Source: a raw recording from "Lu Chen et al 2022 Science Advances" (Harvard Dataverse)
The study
Six awake, head-fixed mice on a wheel were filmed with a one-photon Inscopix miniscope and a behaviour camera during air, heat or von Frey stimulation of the face, with whiskers intact or trimmed; other mice had fibre photometry. The authors' code scores stimuli, whisking and wiping.

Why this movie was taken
It is one of the 36 miniscope sessions: C57 mouse c2h2, whiskers intact, hand-held 0.4 g von Frey pokes (noxious, under 1 s) to the whisker pad every 20-30 s. Stimulus times were not deposited; the tool or a fingertip may enter the camera view. Layer 2/3 barrel cortex, around the C2 barrel, expresses synapsin-GCaMP6f. Large left panel: smoothed local dF/F, brighter for more calcium, broad background changes subtracted; black is each pixel's 30th percentile, white +8.7%, so decreases are hidden. Vessel outlines there can come from motion or blood volume. Top right: raw fluorescence, half size. Bottom right: camera, gamma 0.6. Brain panels are rigidly motion-corrected; contrast is fixed. 160 frames, 0.2 s each (mean of 4), cover 117-149 s of 36 min; the excerpt may be uneventful. Whisk cycles are unresolved, and camera-brain sync is approximate, so sub-second lags are unreliable. Pixel size unknown.

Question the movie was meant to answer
What do barrel cortex calcium signals and the mouse's behaviour do during a session of von Frey pokes?

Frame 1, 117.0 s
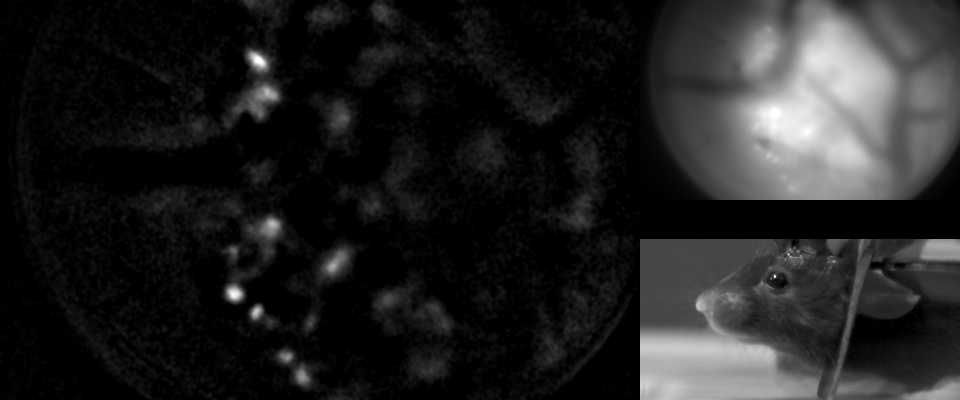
The neurons on view lie in layer 2/3 of the barrel cortex of an awake mouse, around the barrel for whisker C2. Touch or a noxious poke to the whisker pad excites trigeminal afferents, whose signals normally pass through brainstem and thalamus to layer 4 and then to these cells. Spiking opens voltage-gated calcium channels, and GCaMP6f brightens as calcium enters, then fades over several hundred milliseconds. Layer 2/3 is known to fire sparsely and is also modulated by whisking and arousal, so a poke may recruit few cells, and its sensory effect must be separated from that of the movement it provokes.

At present the network shows sparse activity: roughly eight compact spots, probably single somata or tight groups, are well above their own baselines while most of the tissue stays near or below its floor. The fainter, broader patches are probably out-of-focus cells or neuropil. Active spots cluster beside the brightly labelled region, so uneven expression or focus may shape this map as much as activity does. The mouse has its eye open and its forepaws away from its face, and no filament visibly touches the whisker pad. This looks like ongoing activity, although one frame cannot exclude the tail of an earlier response.

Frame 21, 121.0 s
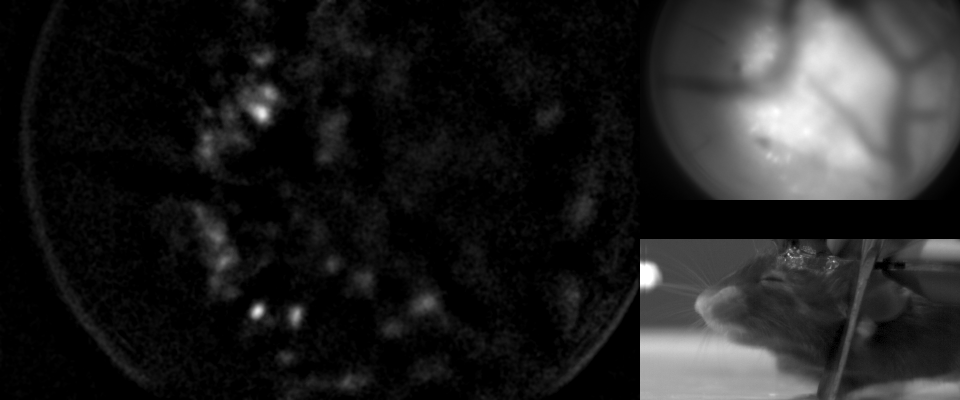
The cortex goes from fading activity to a new, local pattern as a poke reaches the face of a running mouse. Over the first three seconds, while its limbs blur in stride, most of the initially active cells dim. That is slower than GCaMP6f decay alone, so their firing probably tapered off; one low cell instead fires briefly around 118.2 s and fades. The filament comes into view by 118.6 s, meets the front of the snout at about 119.9 s and stays there, loaded, for about a second. The stepping slackens, the lids start to close by 120.8 s, and by 121.0 s the mouse has shut its eye, shifted its ear, spread its whiskers and begun to raise a forepaw. This is a protective response, probably driven by trigeminal reflex circuits, and possibly the start of a wipe.

Two compact spots in the lower field brighten from about 120.2 and 120.8 s, and a cluster beside the upper vessel follows from 120.8 s, along with patches at the edge of the labelled region, while much of the remaining field stays dark. This fits sparse recruitment by touch or nociceptive input, but whisker movement, stepping and arousal could contribute equally. The lens rim also shifts, so residual brain motion may create some of the edge signal; the compact spots are more convincing as neuronal calcium.

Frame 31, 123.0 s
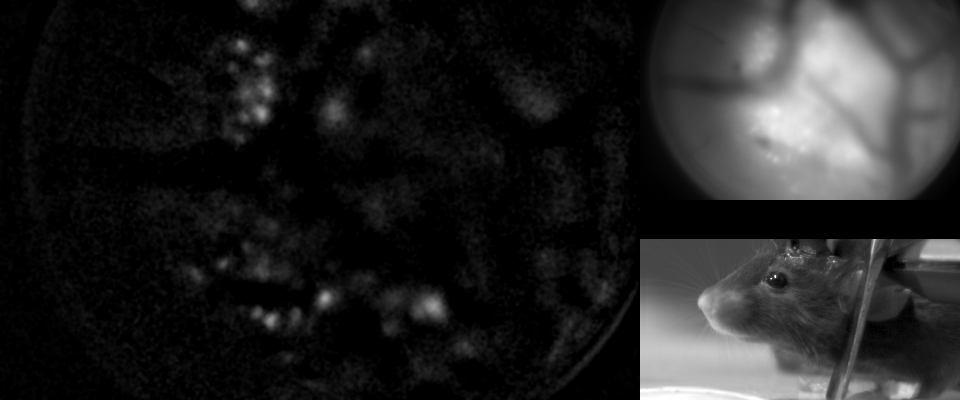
The mouse answers the poke with a brief forelimb lift and recovers within a fraction of a second, while activity in the cortex outlasts the contact and shifts between cells. At 121.2 s a forepaw with spread digits is raised beside the jaw as the filament leaves. By 121.4 s the eye is open and by 121.6 s the paw is back on the wheel, so this looks like an incomplete wipe or a guarding movement; no frame shows the paw reaching the snout. The mouse then runs on.

The cluster beside the upper vessel stays bright for the whole two seconds, longer than one brief calcium transient, which suggests continued firing. The two lower spots hold their positions and fade over about two seconds, as calcium clears after a burst. From about 122.4 s, a compact spot and a larger patch farther along the lower field brighten and persist, and at 122.8-123.0 s another cell starts to rise between the two fading spots. These may be recruited by whisking, locomotion or arousal rather than by touch itself.

Movement also shapes the map: a vessel-shaped streak, a ring of patches around a fixed dark feature and the lens rim brighten until about 122 s, then fade. Raw fluorescence brightens across the whole field over the same period, peaking near 121.8 s. It could be widespread neuropil activity or brain motion, and the local map removes it.

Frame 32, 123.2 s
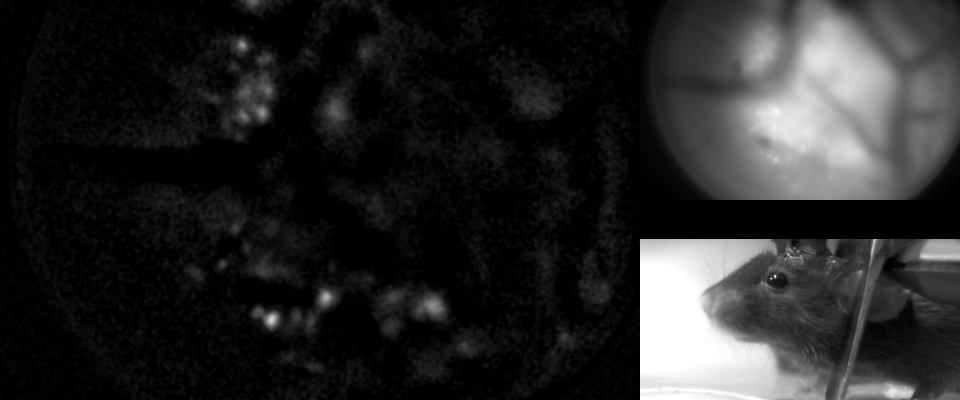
The cortical ensemble from the previous seconds stays active while one more neuron joins it. A compact cell in the lower field, lying between the two spots that lit up at the poke, continues a steep rise that began at about 122.8 s, brightening by nearly half over these 0.2 s without moving. Its raw fluorescence stands out more from its surroundings too, and its immediate neighbour does not brighten with it, so a burst of spikes is a better explanation than a shift of the brain. The cluster beside the upper vessel dims slightly, while the spot and patch farther along the lower field keep nearly the same brightness. GCaMP6f decays over several hundred milliseconds, so this persistence alone cannot distinguish continued firing from lingering calcium signal.

The mouse keeps its eye open and shows no wipe, flinch or touching filament, so nothing indicates a second poke. The background behind its snout brightens abruptly, probably from a change in lighting or something moving out of view. Whiskers in front of the nose become hard to see against it, so their apparent loss should not be read as retraction.

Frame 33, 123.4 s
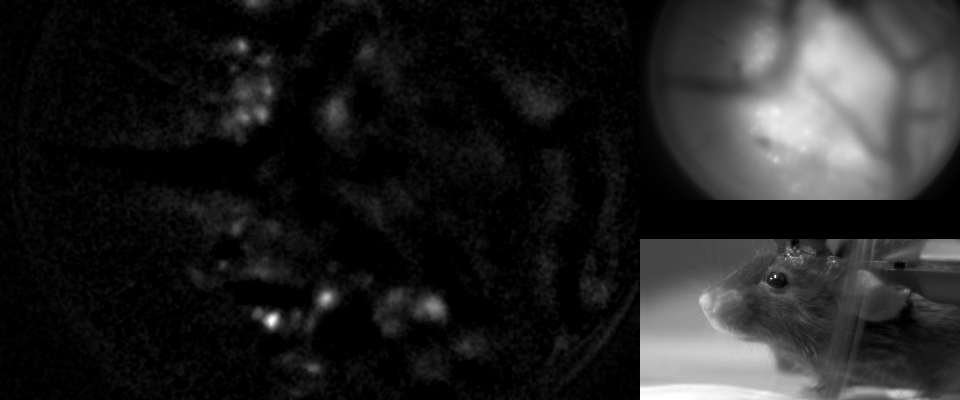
The newly recruited lower cell nears the top of the display range, still in place, while the rest of the ensemble holds or starts to decline. Its rise has now continued for about 0.6 s and shows in raw fluorescence as well, which fits several spikes whose calcium signals sum. The cluster beside the upper vessel dims slightly, as slowly decaying GCaMP6f would, although one cell at its lower edge creeps up. The spot and patch farther along the lower field stay bright. The right-hand vessel outlines and the lower lens rim sharpen, suggesting a further small brain displacement, so the faintest gains elsewhere are poor evidence of spiking.

The mouse keeps its eye open and its snout nearly still, with no flinch or wipe. As the bright background dims, fine whiskers reappear in front of and above the nose, supporting the earlier caution against reading their loss as retraction. The rod crossing the shoulder smears within this averaged frame, so it is moving; it is probably a tool handled by the experimenter, but nothing visibly touches the whisker pad.

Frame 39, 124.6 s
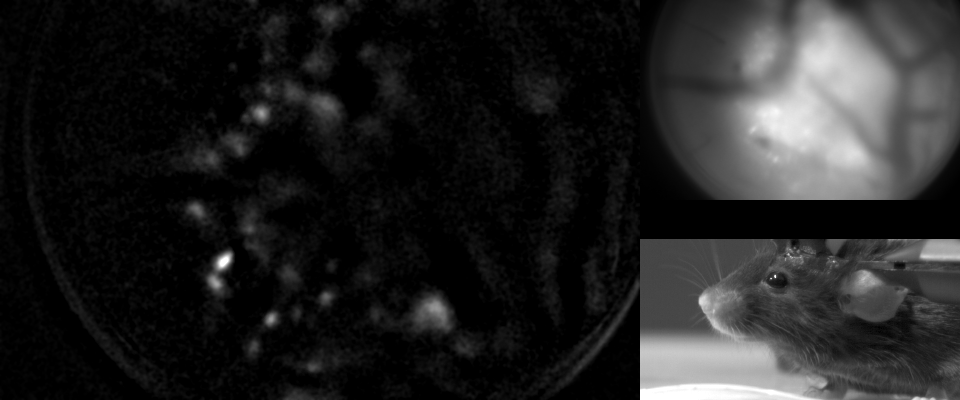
The mouse stops running, and the cortical pattern turns over as it stands still. By 123.8 s its paws are planted and they stay put. Most cells in the cluster beside the upper vessel fade after about three seconds of elevated signal, while a different small group becomes active. From 124.0 s, a compact spot that had been only faintly visible brightens steeply in place below the horizontal vessel. A neighbour touching it follows by 124.2 s and both persist; a third spot nearer the vessel peaks at 124.4 s and is already fading. A rise over a few hundred milliseconds that then holds fits a short burst of spiking in a few cells. The low cell that fired at 123.4 s declines.

The mouse makes no wipe or flinch and the handled rod has gone, so a new poke is unlikely. Its whiskers do change position, with one standing nearly upright above the nose from about 124.2 s. Whisking, the change of state on stopping, or spontaneous firing could be the drive.

The dark vessel band starts to fill in from about 124.4 s, soon after the run ends. Cortical arteries dilate during locomotion in other work [PMC7556878], so blood volume is probably falling back; displacement may add to it, as the lens rim brightens. Either could reshape the broader patches. The sharp new spots are harder to explain that way.

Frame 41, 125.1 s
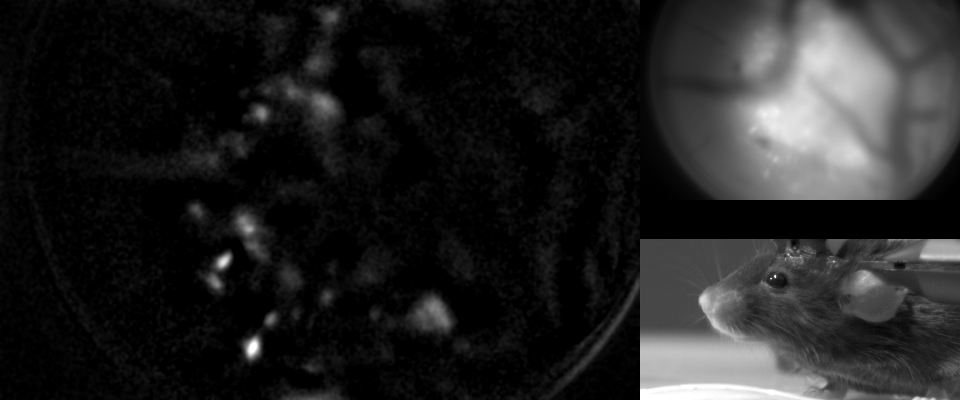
Another neuron joins in while the cells that switched on just before it begin to decline, so activity in this patch of cortex is moving between a few cells rather than rising together. A compact spot low in the field, barely above its floor at 124.6 s, brightens steeply by 124.8 s and further by 125.1 s without moving. This probably reflects a short burst of spikes, with GCaMP6f summing the calcium from each. A broader, elongated patch below the horizontal vessel rises more gently, fitting out-of-focus cells or neuropil.

The earlier touching pair dims, both members by a similar amount, as expected once firing slows and calcium is cleared. The larger lower patch stays elevated.

The mouse holds still with its eye open and nothing touches its face, so spontaneous firing or internal state is a more likely drive than a poke, though unresolved whisking could contribute. The horizontal vessel's band keeps brightening, as expected if blood volume is still falling after the run. Neither that nor slight displacement explains the steep, fixed spot well.

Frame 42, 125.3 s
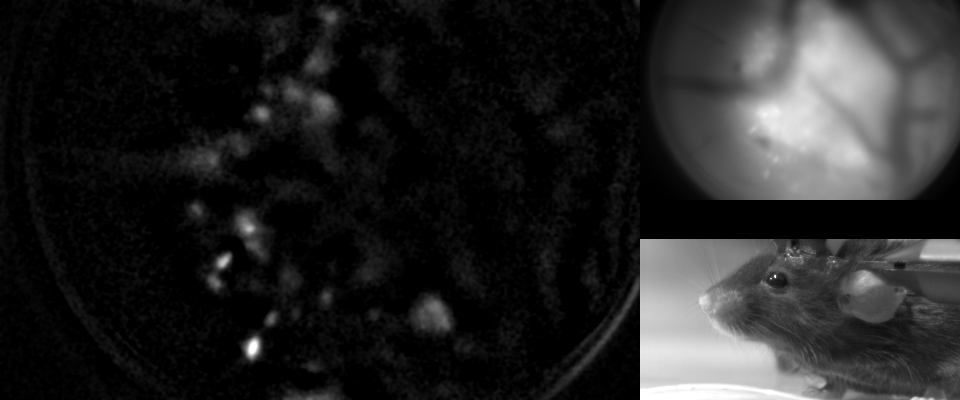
The cortex recruits no clear new cells over these 0.2 s; the small group that fired most recently is carried forward while the pair active before it winds down. The touching pair below the horizontal vessel dims again, continuing the decline already under way, so calcium clearance is now probably outpacing any remaining spiking there. The lowest compact spot stays near the top of the display range, where a further rise would be hidden, so its firing may be continuing or just ending. The patch beside the horizontal vessel gains slightly, but the left lens rim reappears with it, making displacement as likely as neuropil activity.

The mouse keeps its eye open and snout still, with no flinch, wipe or visible contact. The background brightens abruptly again, as at 123.2 s, so the fainter whiskers ahead of the nose are not evidence of retraction. Something moving nearby could alert the mouse before a poke, but no such response is visible yet.

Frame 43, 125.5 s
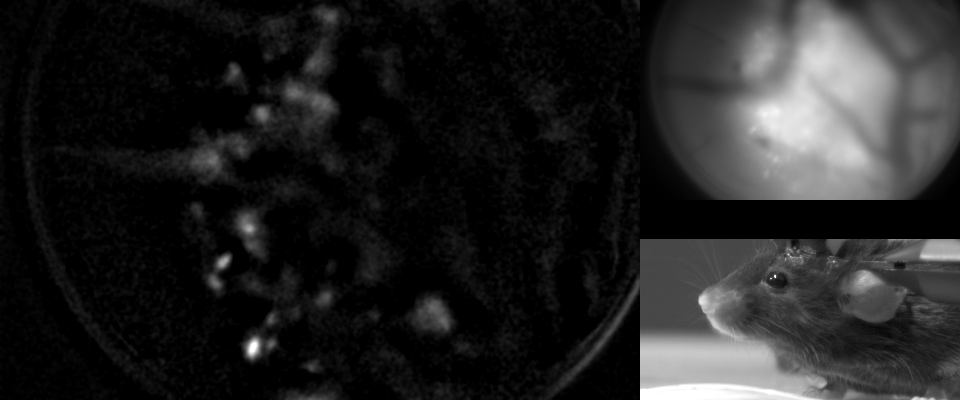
The cortex keeps most of its recent pattern, with one candidate newcomer: a small patch to the side of the upper-vessel cluster, above the horizontal vessel, rises from near its floor. A few spikes in one or a few neurons could do this within 0.2 s. The horizontal vessel's streak and the left lens rim sharpen at the same moment, however, so brain displacement may contribute, and the patch must persist to count as recruitment. The faint spots now beside the lowest bright cell carry the same doubt.

That lowest cell remains near the top of the display range, while the touching pair dims a little further, in line with calcium clearance after its burst.

The mouse keeps its eye open and snout still, with no flinch, wipe or contact. As the background darkens, its whiskers reappear in a fan above and ahead of the nose, with the upright ones close to their previous angles. This again argues against retraction, and no poke response is evident.

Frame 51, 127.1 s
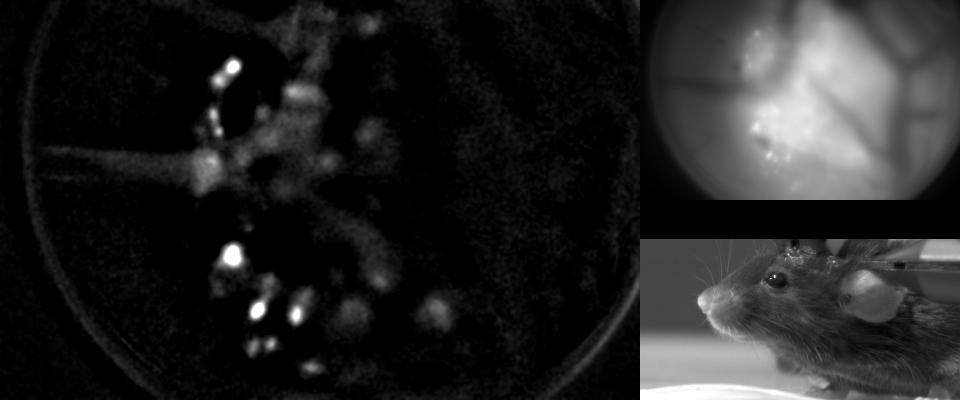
Several cells in this patch of cortex become strongly active within about a second of each other in a mouse standing still, with no poke to drive them. By 126.1 s the newcomer beside the upper-vessel cluster has brightened steeply, supporting the recruitment I held in doubt at 125.5 s, and so has a compact lower spot. A cell at the upper member of the touching pair reaches the display limit by 126.3 s, and two more lower cells approach it by 126.5-126.7 s. A cell next to the newcomer is still climbing at 127.1 s. These staggered rises, held for up to a second, fit repeated spiking. The pair's new bright centre is offset from the earlier one while other spots stay fixed, so an overlapping neighbour is probably firing. Meanwhile the lowest bright cell and the patch above the pair fade, so activity is redistributed.

The strongest cells also rise far above their surroundings in raw fluorescence, which makes calcium the main cause; a slow axial shift could still exaggerate the gains. The horizontal vessel's band keeps strengthening through the stillness, more in keeping with blood volume falling after the run than with a sudden shift.

The mouse stays still with its eye open, so spontaneous activity, arousal or unresolved whisking are likelier drives.

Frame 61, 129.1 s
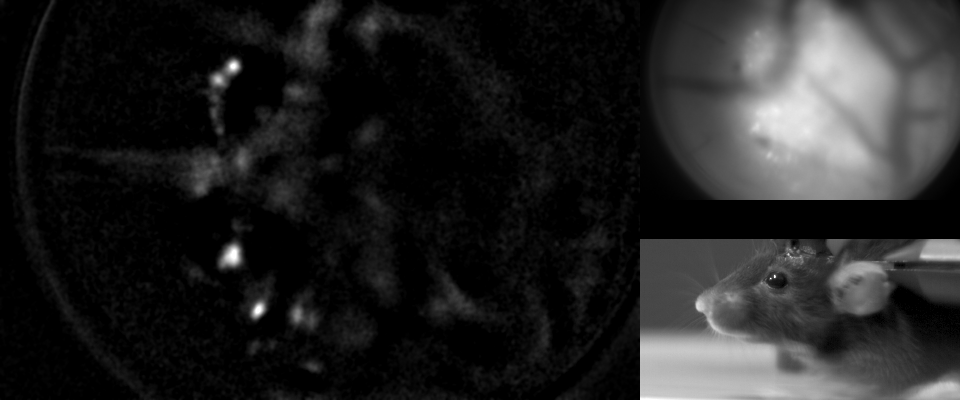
The mouse shifts from stillness to running with whisking, while the resolved cortical ensemble winds down instead of expanding. At 128.1 s its body and limbs blur, and over the next second its ear turns, the wheel and paws keep changing position and its whiskers smear. Its eye stays open and no tool touches the face, so this looks self-initiated rather than a poke response.

The broad lower patches fade between about 127.7 and 128.5 s. The smaller lower spots and the upper-vessel cluster dim more gradually, as expected if firing tapers and calcium is cleared, while two lower cells remain bright. Only a few small spots rise modestly, the clearest beside the horizontal vessel by about 128.1 s, then fade. Raw fluorescence, however, brightens across most of the field from 128.1 to 128.7 s, and the local map subtracts such a broad change. In other work about a third of layer 2/3 barrel neurons increase their activity at running onset [PMC6565743], so a diffuse recruitment may be hidden here, although movement could brighten the field too.

Movement also displaces the brain: vessel-shaped arcs appear at 128.5 s and the lens rim moves, so some dimming may be lost focus. The touching pair's lower member brightens mainly for that one frame, so it says little about which neighbour was firing.

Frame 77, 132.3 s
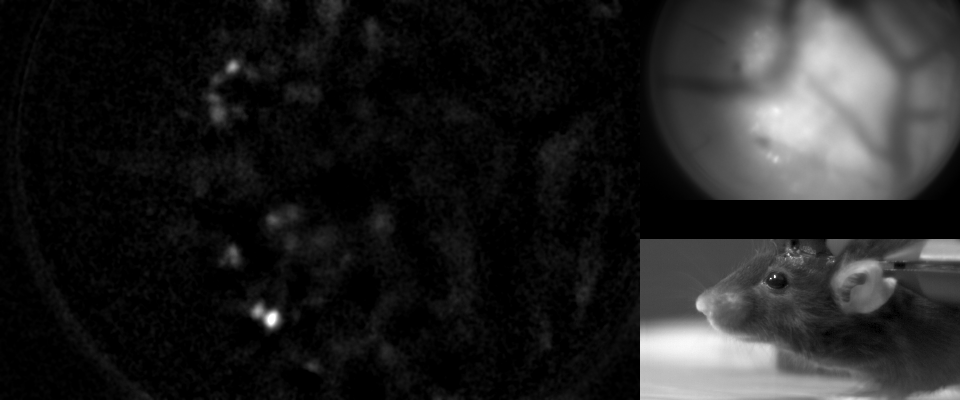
The mouse keeps running and briefly strokes its face, yet cortical activity narrows to a few cells instead of spreading. At 130.7 s a blurred forelimb rises beside the throat and the cheek blurs, and at 131.1 s a second upward stroke crosses the cheek toward the whisker pad. Two strokes 0.4 s apart fit a short facial wipe or grooming movement better than a high step. It comes ten seconds after the poke, no tool touches the face and the eye stays open, so a new poke is unlikely.

The upper-vessel cluster and touching pair dim over seconds, probably through tapering firing as well as calcium clearance. A patch below the horizontal vessel rises by 130.1 s, before the first stroke, and weakens after 131.3 s. One low cell fades, while its immediate neighbour, the cell that fired at 123.4 s, appears by 131.3 s and brightens strongly by 132.3 s. Both spots are visible together and the upper spots stay fixed, favouring a second neuron firing over displacement. Facial contact by the paw could have contributed, but the delay makes this a guess.

The horizontal vessel's streak fades, briefly returns at 131.7 s and fades again, so motion or blood volume still affects the broader patches.

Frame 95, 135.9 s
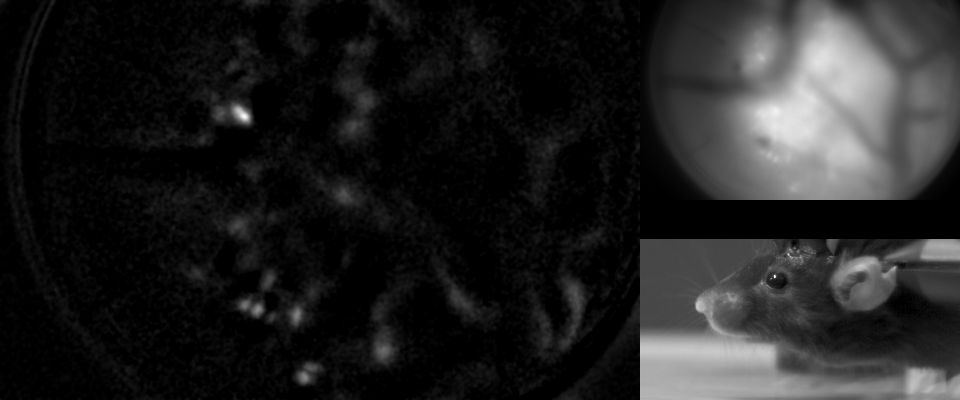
The lower cells take turns rather than firing as a block, and activity then shifts toward the upper-vessel cluster. The strongly active low cell dims by 133.5 s as a cell at the far end of the same row becomes brightest. Three adjacent spots are then separable at 134.7 s, supporting my view that distinct neurons fire there. A compact group nearer the lower rim rises by 133.5 s, holds beyond a second, then fades with the row, as expected if repeated spiking tapers off.

A cell at the lower edge of the upper-vessel cluster brightens from about 133.5 s and steeply by 135.9 s. Its late surge coincides with sharpening vessel arcs and a darkening horizontal vessel, so displacement may inflate it, and the new broad patches are less trustworthy still.

The mouse runs throughout, its limbs and wheel changing from frame to frame, so locomotion, whisking or arousal could contribute. A blurred object appears ahead of the snout at 135.3 s and is gone by 135.9 s; without visible contact, eye closure or wiping, a poke is not established.

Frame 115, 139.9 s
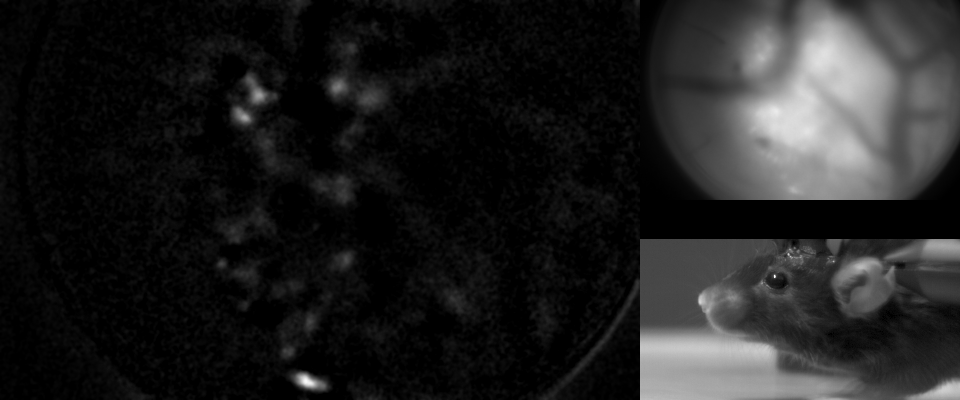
The cortex concentrates its activity in two small sites while the rest of the recent ensemble quiets. The cell at the lower edge of the upper-vessel cluster reaches the display limit by 136.5 s, holds until about 137.9 s, then fades as its neighbour just above rises from 137.3 s and stays elevated. The vessel arcs fade while that cell is still at its peak, so its surge was mainly calcium, and I gave displacement too much weight at 135.9 s.

The group near the lower rim also re-brightens strongly by 137.3 s and stays high for over two seconds, longer than a single transient, which suggests repeated spiking. It stretches sideways from 138.5 s, either because an adjoining cell fires or because focus shifts near the lens edge. The row of low cells sinks toward its floor, and a broad central patch peaks around 137.3 s, then weakens.

The mouse keeps its eye open and goes on running. No tool or wipe appears, so spontaneous or movement-related drive is likelier than a poke.

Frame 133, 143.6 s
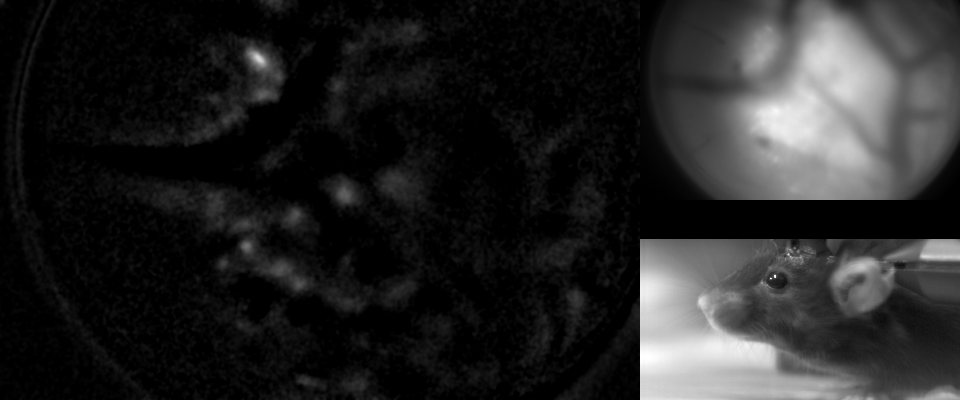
The running mouse receives a second poke, about 20 s after the first, and swipes upward at the end of it, but the cortex answers weakly. A filament reaches the upper snout at about 140.4 s and stays there, angled down onto it, for about 1.2 s; contact depth cannot be seen. The whisker pad changes shape, and at 141.4-141.6 s a forelimb swings up past the cheek and a paw blurs under the chin while the snout and filament jerk. By 141.8 s the filament is leaving and the limbs are striding again. This looks like a brief wipe or an attempt to push the filament away. Unlike at the first poke, the eye stays open.

Several low cells brighten modestly by 140.5 s, another by 141.2 s, and most fade by about 142.4 s, fitting sparse sensory recruitment. The group near the lower rim instead declines throughout, as its earlier firing tapers. A compact central spot rises by 142.6 s and a spot in the upper-vessel cluster flickers at 142.4 s, then brightens by 143.6 s, too late for a direct touch response; movement or arousal could drive them.

The horizontal vessel is dark by 140.4 s, and the darkening deepens along its branches to 143.6 s after some 15 s of running. Increased blood volume is the likelier cause, since locomotion dilates cortical arteries in other work [PMC7556878]; brightened vessel borders and the shifting lens rim show that displacement adds to it.

